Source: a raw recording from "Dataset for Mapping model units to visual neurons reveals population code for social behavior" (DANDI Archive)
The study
Lobula columnar (LC) neurons carry visual signals from the fruit fly's optic lobe to the central brain, where each type's axons converge in one optic glomerulus. The authors ask how LC types together encode the sight of a female and guide male courtship, using silencing, modelling and imaging.

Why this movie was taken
It is one of many recordings made to measure visual responses of five LC types (LC6, LC11, LC12, LC15, LC17); the file does not say which type this is. A head-fixed male, 4-7 days old, stood on an air-supported ball; a screen on his right showed moving spots and an animated female. Stimulus times are not recorded. The massed axon terminals in one right-hemisphere glomerulus express GCaMP6f (brighter when calcium rises). Single-plane two-photon imaging. Left: fluorescence. Right: smoothed rise above each pixel's 25th percentile in the clip, black to white. The clip is 59.7 s of a longer session: 200 frames, 0.3 s apart, each averaging 15 raw frames. Sideways motion was corrected; movement in depth and bleaching were not. Fine speckle is photon noise. Scale not recorded; the picture may be rotated or mirrored. The excerpt was not chosen for its content and may be uneventful.

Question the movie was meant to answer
Does calcium in these axon terminals change during the visual session, and if so when and where in the glomerulus?

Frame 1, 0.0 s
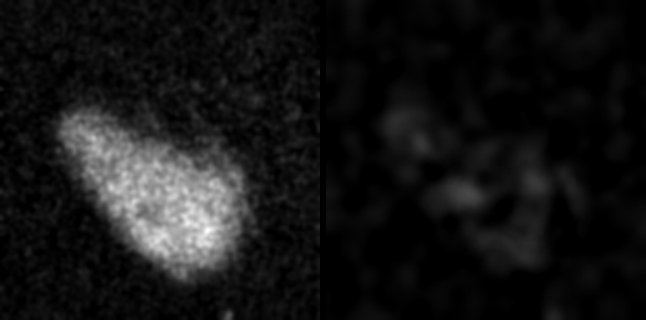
The terminals of one LC population fill this optic glomerulus, a compact, tapered neuropil where dozens of axons from the lobula intermingle so tightly that GCaMP6f reports their pooled calcium rather than single cells. Each LC neuron's dendrites sample a small patch of visual space in the lobula. When a preferred feature, such as a small moving object, crosses that patch, depolarization should reach the terminal, open voltage-gated calcium channels and drive transmitter release onto central-brain neurons. In LC glomeruli generally, the retinal map is largely lost or coarsened, so a moving target need not produce a spot that travels across the neuropil. The experiment asks whether spots or a moving female, which a courting male must track, engage this channel.

At present the terminals sit close to their resting level. The resting fluorescence fills the whole glomerulus, which shows dense sensor expression and some basal calcium, but brightness here also depends on how much axon is packed into the plane. The rise above baseline is weak and patchy, strongest in one small mid-glomerular patch. That could be slight local activity or the tail of an earlier response, but photon noise or a small depth shift could also produce it, so one frame cannot establish a response.

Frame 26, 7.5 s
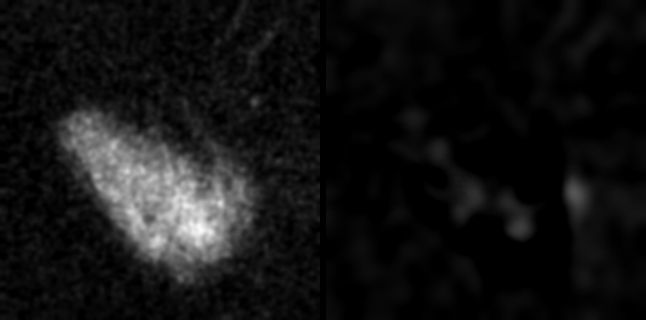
The terminals show no glomerulus-wide calcium rise over these 7.5 s, so nothing suggests that the LC population was recruited together. The broadest gain comes early: at 0.6 s terminals in the tapered half stand about 13% above rest, the blunt end hardly at all, and this fades by 2 s. Later, small patches brighten in different places and mostly fade within about a second. Most of this probably comes from the brain moving in depth. At 1.2 s and again now, thin processes appear outside the glomerulus just as the side of its blunt end and some interior patches brighten, while neighbouring terminals stay dark in the rise map. From 3.3 to 4.5 s the pattern differs, with gains near two opposite borders while the tapered half dims. A tilted or shifted plane would swap one set of axons for another in this way, and a walking or straining fly can push its brain like that.

Calcium entering a few terminals could still contribute, above all at 0.6 s, but it cannot be separated from this movement. The mid-glomerular patch in the first frame now looks less like activity for the same reason.

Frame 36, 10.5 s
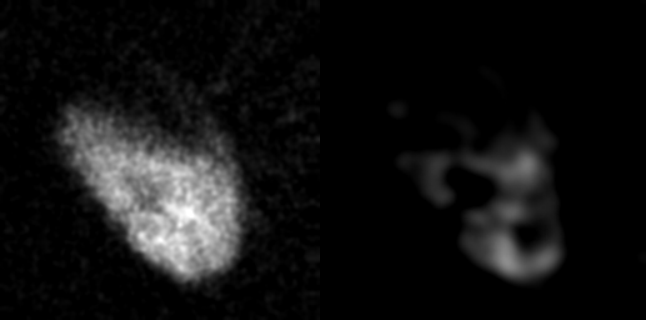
Many terminals in the blunt half of the glomerulus brighten together by 10.5 s, reaching 15-20% above rest, with less than 10% in the tapered half. The patches at 7.5 s fade first, along with the thin processes outside, which supports movement as their cause. From 8.4 to 9.9 s the population stays near baseline, and then the rise builds within about 0.6 s, which suits GCaMP6f reporting calcium entry into many axons.

Over the same 0.6 s the background outside the glomerulus falls. That loss hides part of the gain everywhere, so the rise is larger than it looks and the tapered end only seems to dim. The cause is not recorded. Stray light from the screen is a likely one, which would mean that something dark is appearing there. In other flies a dark moving spot drives all five candidate LC types (PMC9651947).

The plane shifts too: a dark gap opens mid-glomerulus, and the gain is concentrated at the blunt margin and shoulder, the two borders that brightened from 3.3 to 4.5 s. Movement therefore explains part of the pattern. Spread to the rest of the population would favour calcium.

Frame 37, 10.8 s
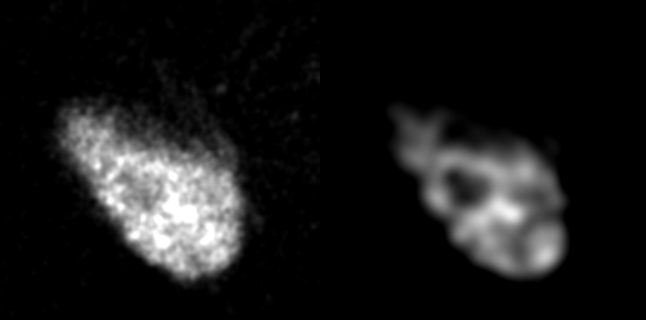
The LC terminals now brighten together across nearly the whole glomerulus, the first rise here that looks like shared activation of the population. Within 0.3 s the increase spreads from the blunt half into the tapered end and fills the quiet pocket inside the blunt end, so that every part stands roughly 35-50% above rest. The brain movements earlier in the clip changed the total by less than a tenth, and the outline barely changes in this step, so calcium entering many axons at once explains it much better than a depth shift.

The background outside keeps falling, so the fluorescence understates the gain. If that fall is stray screen light dimming, a dark object is growing or darkening while the terminals respond. Stimulus times are not recorded, so this remains a guess. A dark feature exciting many LC dendrites could recruit the population this way, probably increasing transmitter release.

The rise is uneven, strongest beside the mid-glomerular gap and near the blunt margin. Those terminals may be driven harder or packed more densely, and part of the margin's gain probably comes from the displaced plane. The gap may be a place with few terminals.

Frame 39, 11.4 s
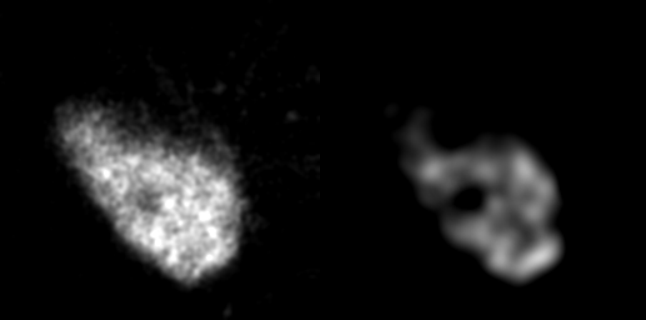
The LC population reaches the peak of its shared calcium rise at 11.1 s, about 45% above rest, and then begins to fall back as calcium entry slackens and terminals clear what has entered. By 11.4 s the average gain is about 35%. The decline is shared: the tapered end still holds about 30% and the blunt end about 40%. A broad rise that peaks within a second and wanes across all terminals suits GCaMP6f far better than the brief, scattered patches seen earlier, so it strengthens the case for real activation.

The background outside the glomerulus has now sunk below the darkest level the picture can show. This makes the tapered end look almost quiet when it is not. If the background is stray screen light, the screen is still darker than usual while the terminals begin to decline, as they would if they respond mainly to the change itself. Adaptation in the circuit could do the same.

The blunt margin stays brightest. Movement remains a rival there, because the mid-glomerular gap blurs at 11.1 s and sharpens at 11.4 s, and that margin also brightens whenever the plane is displaced.

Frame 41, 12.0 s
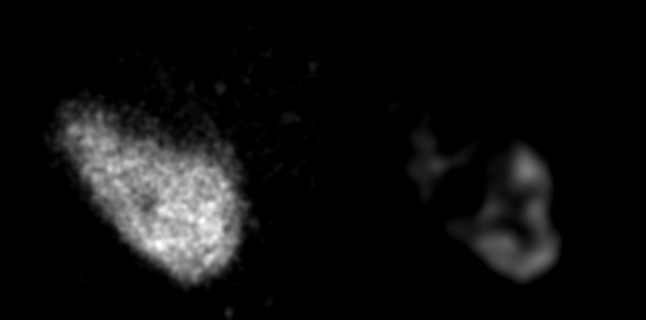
The LC terminals continue to clear their calcium, but the shared rise is only about half gone. The average gain falls to about 24% at 11.7 s and 20% at 12.0 s, and nearly all of the glomerulus still stands at least 10% above rest. Terminals toward the tapered end and around the mid-glomerular gap seem to be back at baseline only because the background remains far below its usual level and takes its share of brightness from them too. Losing half the peak in under a second suits GCaMP6f unbinding and calcium extrusion after a burst of entry.

The blunt half keeps slightly more signal than the tapered half, strongest along its margin and shoulder. That could mean a larger starting rise or slower clearance there, but the same two places brighten when the plane is displaced, so movement probably adds to them.

The drive to these neurons has probably weakened. Whether it has stopped is uncertain, because the dim background, if it is stray screen light, suggests that something dark is still on the screen.

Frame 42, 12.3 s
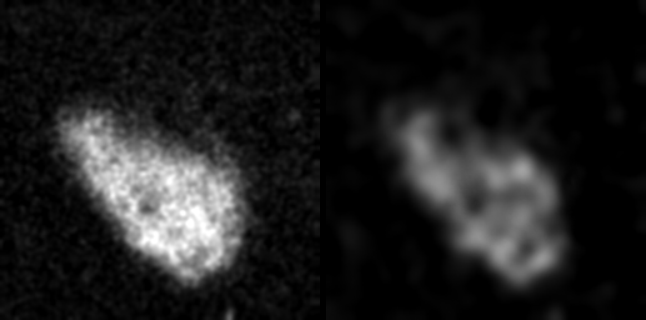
The LC terminals are still in the tail of their shared rise. They look as if they brighten again, but the background outside the glomerulus jumps back to its usual level in the same 0.3 s, which restores brightness everywhere at once. Most of the step, about three quarters, comes from this return. The population stands about 25% above rest, close to the 20% it held at 12.0 s.

A small real gain may remain, mainly in the tapered end, which goes from about 20% to 30% while the blunt end slips slightly. A weak renewal of calcium entry could do this, and so could a small change of plane, since the blunt margin and shoulder lose some of their excess.

The background fell over about a second but returned within a single frame, as stray screen light would if a dark object grew and was then removed at once. That would make this the moment a stimulus ended. It is a guess, but a terminal population that keeps decaying through the return would fit neurons that answer dark features more than the screen brightening again.

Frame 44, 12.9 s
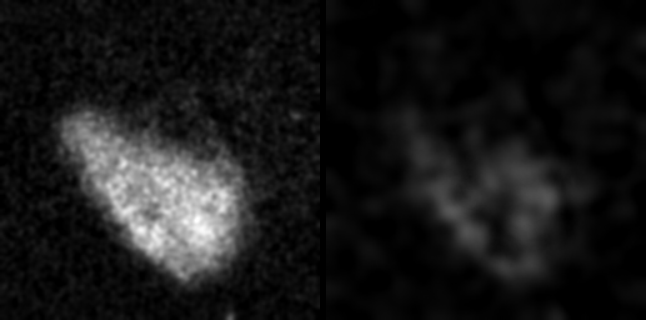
The LC terminals keep clearing their calcium, and the shared rise fades smoothly, from about 25% above rest at 12.3 s to 17% at 12.6 s and 10% now. The background is steady over these frames, so this part of the decay can be read directly. All parts of the glomerulus fall together, with the tapered end, middle and blunt end within a few percent of one another. That is what calcium extrusion and GCaMP6f unbinding across one population would produce.

At 12.6 s the gain seems to form a thin rim along the margin, but the interior has not lost its signal: it stands about 17% above rest and the rim about 22%. A rim is hard to explain by synaptic drive, because LC axons are not known to be sorted into a shell and a core. A small depth shift, hinted at by the blurring of the mid-glomerular gap, would bring a little extra axon into the plane at the edges.

The rise that began near 10.5 s is therefore best read as one population response that peaked at 11.1 s and took about two seconds to fade to a quarter of its peak.

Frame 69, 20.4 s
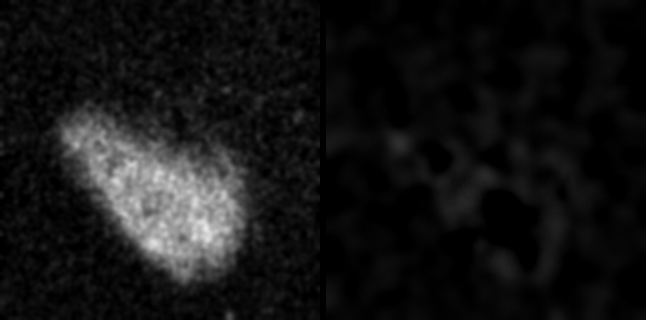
The LC terminals end this interval at rest, after a second shared rise between 16.5 and 18.3 s. The population first finishes its earlier decay, reaching baseline by about 14.4 s. At 16.5 s it brightens within 0.3 s to about 15% above rest, and most of the glomerulus takes part, with small clusters in the blunt end and a strip beside the mid-glomerular gap standing out. The rise has two peaks, at 16.8 and 18.0 s, with a dip to about 10% between them, and it is nearly gone by 18.9 s. At the second peak the flank toward the tapered end is brightest.

A depth shift occurs during this event but does not follow its time course. The thin process outside the glomerulus is absent at the onset, brightest during the dip at 17.1-17.4 s when the blunt tip dims, and faint again by the second peak. Movement therefore better explains the dip and the changing patches, while a modest calcium rise shared by many axons better explains the two peaks. The background stays level throughout, unlike during the rise at 10.5-12.3 s, so nothing here hints at what drove them.

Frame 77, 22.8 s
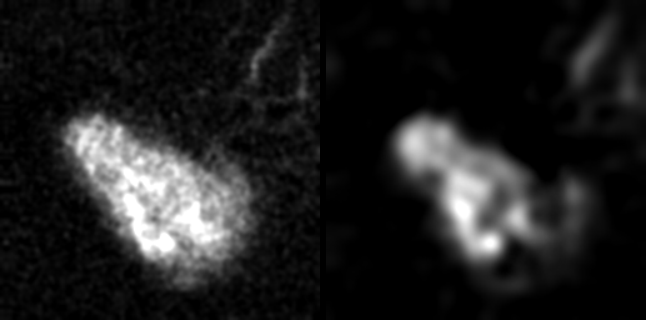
The LC terminals brighten abruptly at 22.8 s, to about 30% above rest, while the plane through the glomerulus changes at the same moment. Until 21.9 s the population stays near baseline, with only weak gains along the blunt margin while the tapered end dims, a pattern that suits a slow drift in depth. By 22.5 s that pattern has reversed, with the tapered end and middle rising, and within another 0.3 s terminals in the tapered end reach about 50%, while the blunt end lags at about 10%.

Thin, branching processes outside the glomerulus come into view in that same step, and the blunt end turns diffuse. A sudden brain movement, perhaps as the fly walks or strains, probably brought in different axons. Yet the same process was brighter still at 17.4 s, when the glomerulus stood only about 10% above rest and the blunt tip was at baseline. A similar displacement therefore gives much less than this, so calcium entry probably makes up most of the new gain. The background outside also starts to fall slightly, as it did at 10.2 s. If brightness decays across all parts in proportion, calcium would gain further support.

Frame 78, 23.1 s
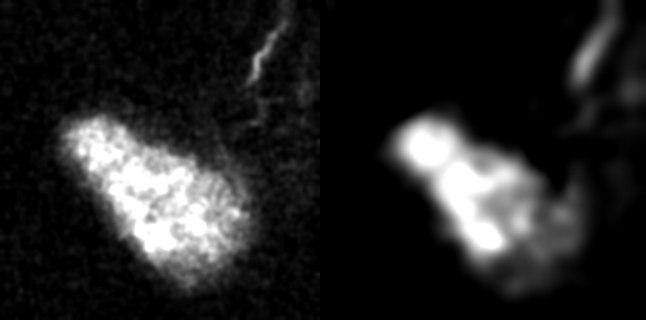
The LC terminals brighten further, giving the strongest rise so far in the tapered end and along the adjoining flank. Within 0.3 s the tapered end goes from about 50% to 70% above rest, beyond the top of the display range, the flank joins it as a nearly continuous band, and terminals across the middle fill in. The blunt end gains least, but it too doubles, from about 10% to 25%, so almost the whole population is raised.

The outline of the tapered end barely changes during this step, so continued calcium entry into axons already in the plane is a good explanation, and GCaMP6f commonly keeps climbing for a few hundred milliseconds during a burst. Movement has not stopped: outside the glomerulus one process sharpens while its neighbour fades. That process is now about as bright as at 17.4 s, when a similar displacement came with only a small gain, which again favours calcium.

The background outside has fallen further, as during the rise near 11 s. If that is stray screen light, both large rises began while something dark appeared on the screen. The lagging blunt end may be less driven or partly leaving the plane, so this is not yet evidence for regional recruitment.

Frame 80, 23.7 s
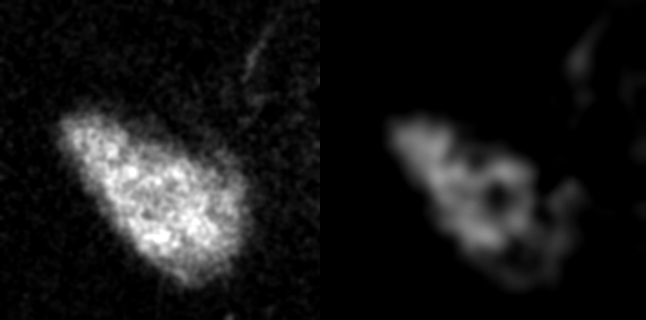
The LC terminals lose about half of their rise within 0.6 s, as expected if a calcium burst has ended. At 23.4 s the tapered end and the flank band are still brightest, though below their peak. By 23.7 s the tapered end has fallen from about 70% to nearly 40% above rest and the blunt end from about 25% to 14%. Brightness therefore drops in proportion everywhere, as sensor decay in one population would have it, and nearly all of the glomerulus remains raised. A pocket in the middle looks almost quiet, partly because the background outside is still low and hides some of the gain.

The plane is also returning toward its earlier position: the process outside fades in step, a side branch beside it appears briefly at 23.4 s, and the diffuse blunt end regains its margin. Brightness and outline reverting together keeps movement in play. But movement alone should reverse mainly the tapered-to-blunt difference, not halve the gain at both ends, so I still give calcium the larger share. The gain left in the tapered end and flank is probably calcium being cleared, and its next few frames matter.

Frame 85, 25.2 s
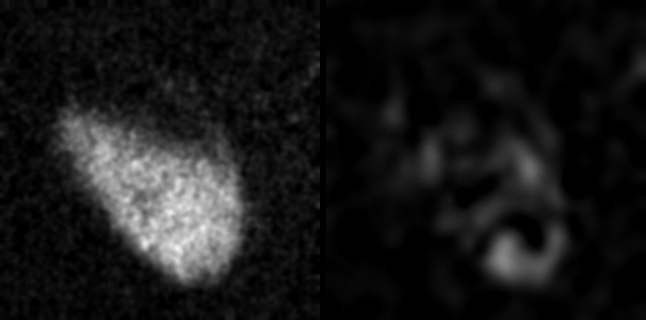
The LC terminals brighten together again before the earlier rise has fully cleared, and then return close to rest. At 24.0 s the outside process is gone, yet the population still stands about 12% above rest in both the tapered and blunt halves, so lingering calcium explains the remainder better than movement does. It looks smaller because the background is still low. At 24.3 s the background returns to its usual level within one frame, as it did at 12.3 s, and this supplies part of the new brightening. The rest is real: the gain keeps growing with the background steady, to about 25% at 24.6 s, strongest in the flank leading to the tapered end and across the middle, while the outside process stays absent.

A second brief volley reaching many axons could do this, with GCaMP6f fading over the next 0.6 s. If the returning background is stray screen light, the volley came as the screen changed back, but that is a guess. Movement still contributes: the blunt end becomes rounder from 24.3 s. By 25.2 s only a hooked patch in the blunt end stands out, as the tapered end dims. That opposite change suits a tilted plane better than selective drive.

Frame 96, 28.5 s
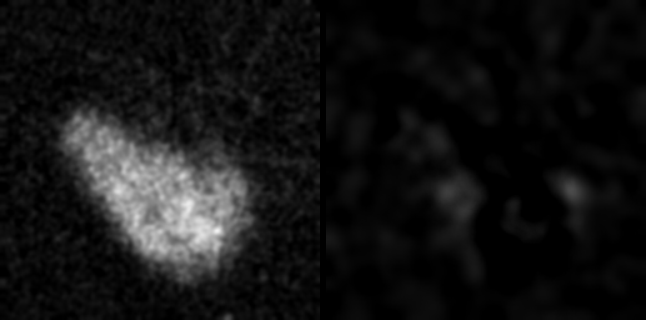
The LC terminals are mostly at rest over these 3.3 s, with no shared calcium rise. The hooked patch along the blunt margin, joined by a strip up the adjoining flank, lasts until about 26.4 s, weakens by 27.0 s and is gone by 27.3 s. That is long for GCaMP6f to clear one brief burst, so either those axons received weak continued input or the plane stayed slightly displaced. Displacement is more likely, because the middle falls to baseline and its dark gap sharpens while the margin stays raised.

After a quiet second, two new patches appear by 28.5 s on opposite sides: one beside the mid-glomerular gap, which becomes less distinct, and one at the side of the blunt end, where the outline bulges. The blunt tip meanwhile turns diffuse and dims. Such paired gains and losses suit another depth shift better than selective drive, so neither patch is good evidence of a local visual response.

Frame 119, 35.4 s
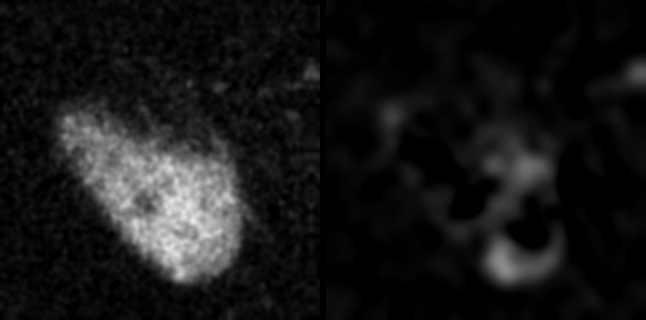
The LC terminals stay near rest for several seconds, then show a modest rise from 34.2 to 35.1 s, followed by a change that is mostly movement. The paired patches of 28.5 s are gone by 29.7 s, and only weak, shifting gains remain through 33.9 s, so nothing suggests sustained drive to the population.

At 34.2 s terminals brighten within one frame, by about 14% in the tapered end and 5% in the blunt half, and hold that level for about a second while the outline changes little. A weak volley, or weak drive lasting about a second, could do this. But the gain is no larger than movement has produced before, and it ends just as the plane shifts, so it remains only a candidate.

By 35.4 s the tapered end is back at rest. A crescent along the blunt margin and a patch in the adjoining shoulder are now brightest, the mid-glomerular gap sharpens and processes appear outside the glomerulus. The crescent resembles the hooked patch of 25.2 s. The brain probably returned to a similar displaced depth, exposing extra axon at that edge, although repeated drive to those axons cannot be excluded.

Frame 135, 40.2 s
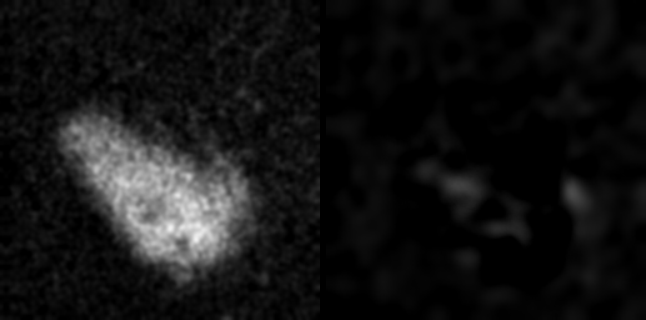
The LC terminals show no shared calcium rise over these 4.8 s, and the long-lived crescent at the blunt margin now looks mainly like a displaced plane. At first the tapered half sinks to about 13% below its resting level, from 35.7 to 36.6 s, while the crescent stays about 30-40% up, the exchange a tilted plane would give. The crescent then lasts until 39.3 s, fading somewhat by 37.8-38.1 s and strengthening again, while the pocket just inside it stays at baseline. GCaMP6f would not hold a single brief burst that long, so calcium alone would require continued or repeated drive to those axons.

What ends it favours movement: between 39.3 and 40.2 s the crescent disappears as the pointed blunt end becomes rounder, its tip turns diffuse and its side bulges outward. Weak gains then appear at that bulge and in the middle, much like the paired patches of 28.5 s. The brain probably moves between similar depths, exposing different axons each time. Repeated drive to the crescent axons, which I left open at 35.4 s, is therefore less likely, though weak local calcium could still be hidden beneath the movement.

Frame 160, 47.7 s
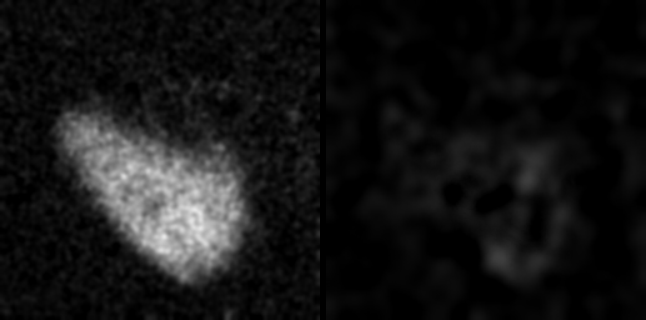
The LC terminals stay near rest over these 7.5 s, with no shared calcium rise, and the weak local gains mostly track the depth of the plane. The patches in the middle and at the side of the blunt end last until 41.4 s and largely fade by 42.6 s, and the population is close to baseline at 43.8 and 45.3 s. Nearly the same set returns at 46.5 s, just as thin processes appear outside the glomerulus and the side of the blunt end turns diffuse.

By 47.7 s that set is gone. The blunt end is pointed and sharp-edged again, the mid-glomerular gap reopens, and faint gains lie along the blunt margin and shoulder, where the earlier crescent was. Two recurring patterns, each tied to its own outline, suit a brain shifting between similar depths better than two groups of axons driven in turn. A volley shorter than about a second could be missed here, but sustained drive to the population looks unlikely.

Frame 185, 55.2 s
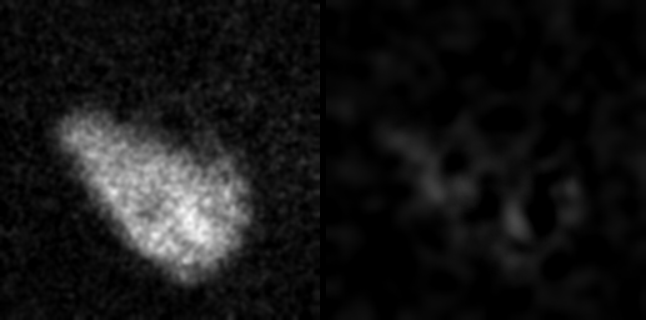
The LC terminals again show no shared calcium rise, and the population ends near rest. From about 48.3 to 52.2 s the blunt-margin crescent and shoulder patch stay raised, and the tapered end and middle dim with them, most clearly from 49.5 to 50.1 s, when the tapered end sinks about 10% below rest. By 52.8 s both gains are gone, the side of the blunt end bulges and weak patches appear there and in the middle. These fade and shift, leaving a faint interior streak and weak gains toward the tapered end at 55.2 s.

Inhibition could lower basal calcium in the tapered-end terminals while other axons are driven. But the gains last nearly four seconds and give way to the other pattern as the outline changes, so a brain moving again between similar depths is more likely. With its earlier appearances, the crescent recurs at uneven intervals, perhaps following the fly's posture or effort. The background stays level here, unlike during the large rises near 11 and 23 s, which remain the best candidates for population activation.

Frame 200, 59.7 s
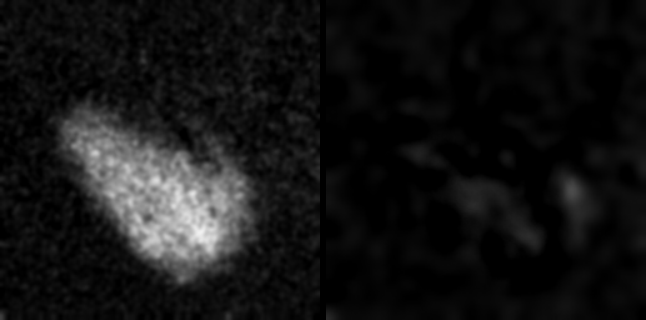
The LC terminals end the clip near rest, with no shared calcium rise over these last 4.5 s: the population total stays within about 3% of its resting level. The weak interior gain in the blunt half changes shape and position but never spreads. It is clearest at 56.7-57.3 s, alongside patches in the middle and at the side of the blunt end, just as thin processes appear outside the glomerulus. By 59.7 s the side of the blunt end is raised again, a band runs through the middle, and a dark notch indents the adjoining flank. This resembles the bulging-side pattern of 28.5 and 46.5 s, so the brain has probably returned to a similar depth, though weak local calcium cannot be excluded.

Across the clip, two episodes stand out as population responses: the rise that peaked at 11.1 s, and the one at 22.8-23.4 s with its second peak at 24.6 s. Smaller shared rises came at 16.5-18.3 s and perhaps at 34.2-35.1 s. Both large episodes began as the background dimmed, which may mark a dark stimulus, but without stimulus times this is not proof, and movement prevents any firm claim about regional recruitment.

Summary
LC neurons sample small patches of visual space in the lobula and pool their axons in one optic glomerulus, where calcium entry drives transmitter release onto central-brain neurons. GCaMP6f reports that pooled calcium here, against a resting signal that outlines the whole glomerulus.

The terminals were near rest for most of the 59.7 s. A shared rise began at about 10.5 s, peaked at 11.1 s some 45% above rest, and decayed smoothly to about 10% by 12.9 s. A modest shared rise of about 15% came at 16.5-18.3 s. A second large rise peaked at 23.1 s, about 70% in the tapered end and 25% in the blunt end, and was followed by a smaller peak of about 25% at 24.6 s. A rise of about 8% at 34.2-35.1 s is a weak candidate.

The background outside the glomerulus fell during both large rises (10.2-12.0 and 22.8-24.0 s), each time gradually and with an abrupt return. Until it returned, it hid part of the calcium signal.

Most other gains recurred as two patterns: a blunt-margin crescent (35.4 s) and a bulging side with a band through the middle (59.7 s). Each came with its own outline, so the brain probably moved between similar depths.

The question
Yes, calcium very probably rose in many terminals, at 10.5-12.9 s and again at 22.8-24.9 s. Nearly the whole glomerulus took part, and the gains far exceed the changes of less than a tenth in the total seen while the brain moved at other times. At 22.8-23.4 s the plane also shifted, but a similar shift at 17.1-17.4 s came with only about a 10% gain.

Where calcium rose is not resolved. The extra gain at the blunt margin near 11 s and in the tapered end at 23 s may reflect axon density or depth.

Whether these were visual responses is not proven. The falling background may be stray screen light as something dark grew or appeared. A dark spot drives all five candidate LC types (PMC9651947), and LC6, unlike LC11, also answers dark looming strongly (PMC5293491). In two other flies of this dataset each fall also came with a rise in the axons. In a third, falls came without a clear response and the largest rise came without a fall, so bright terminals do not cause the fall.

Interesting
1. The background falls may be an unrecorded stimulus marker. I am confident that they are real and spread over the image, fairly confident that they are not produced by the neurons, and unsure that they are screen light. Aligning them with the stimulus log, or imaging with the laser off while the screen plays, would test this.

2. The two recurring patterns may mark repeated body states, such as walking or straining, that displace the brain. I am fairly confident that movement dominates and unsure of the behaviour. Walking matters for reading responses, because it weakens small-object signals in LC11, LC12 and LC15 but not detectably in LC6 or LC17 (PMC9651947). Ball video, volumetric imaging and a calcium-insensitive red marker in the same axons would test this.

3. At 23.1 s the tapered end brightened nearly three times as much as the blunt end, whereas at 11.1 s the two rose about equally. Different LC axons might be recruited by different stimuli. My confidence is low because the plane shifted. Repeated spots at several retinal positions, imaged in volume with sparse labelling, would separate regional drive from depth.

4. A small dark gap persists in the middle of the glomerulus, sharp at 12.0 and 35.4 s and indistinct at 59.7 s. Some unlabelled structure, perhaps a large neurite of another neuron, glia or a trachea, probably passes there. A high-resolution stack with a membrane or glial marker, compared with the connectome, could identify it.

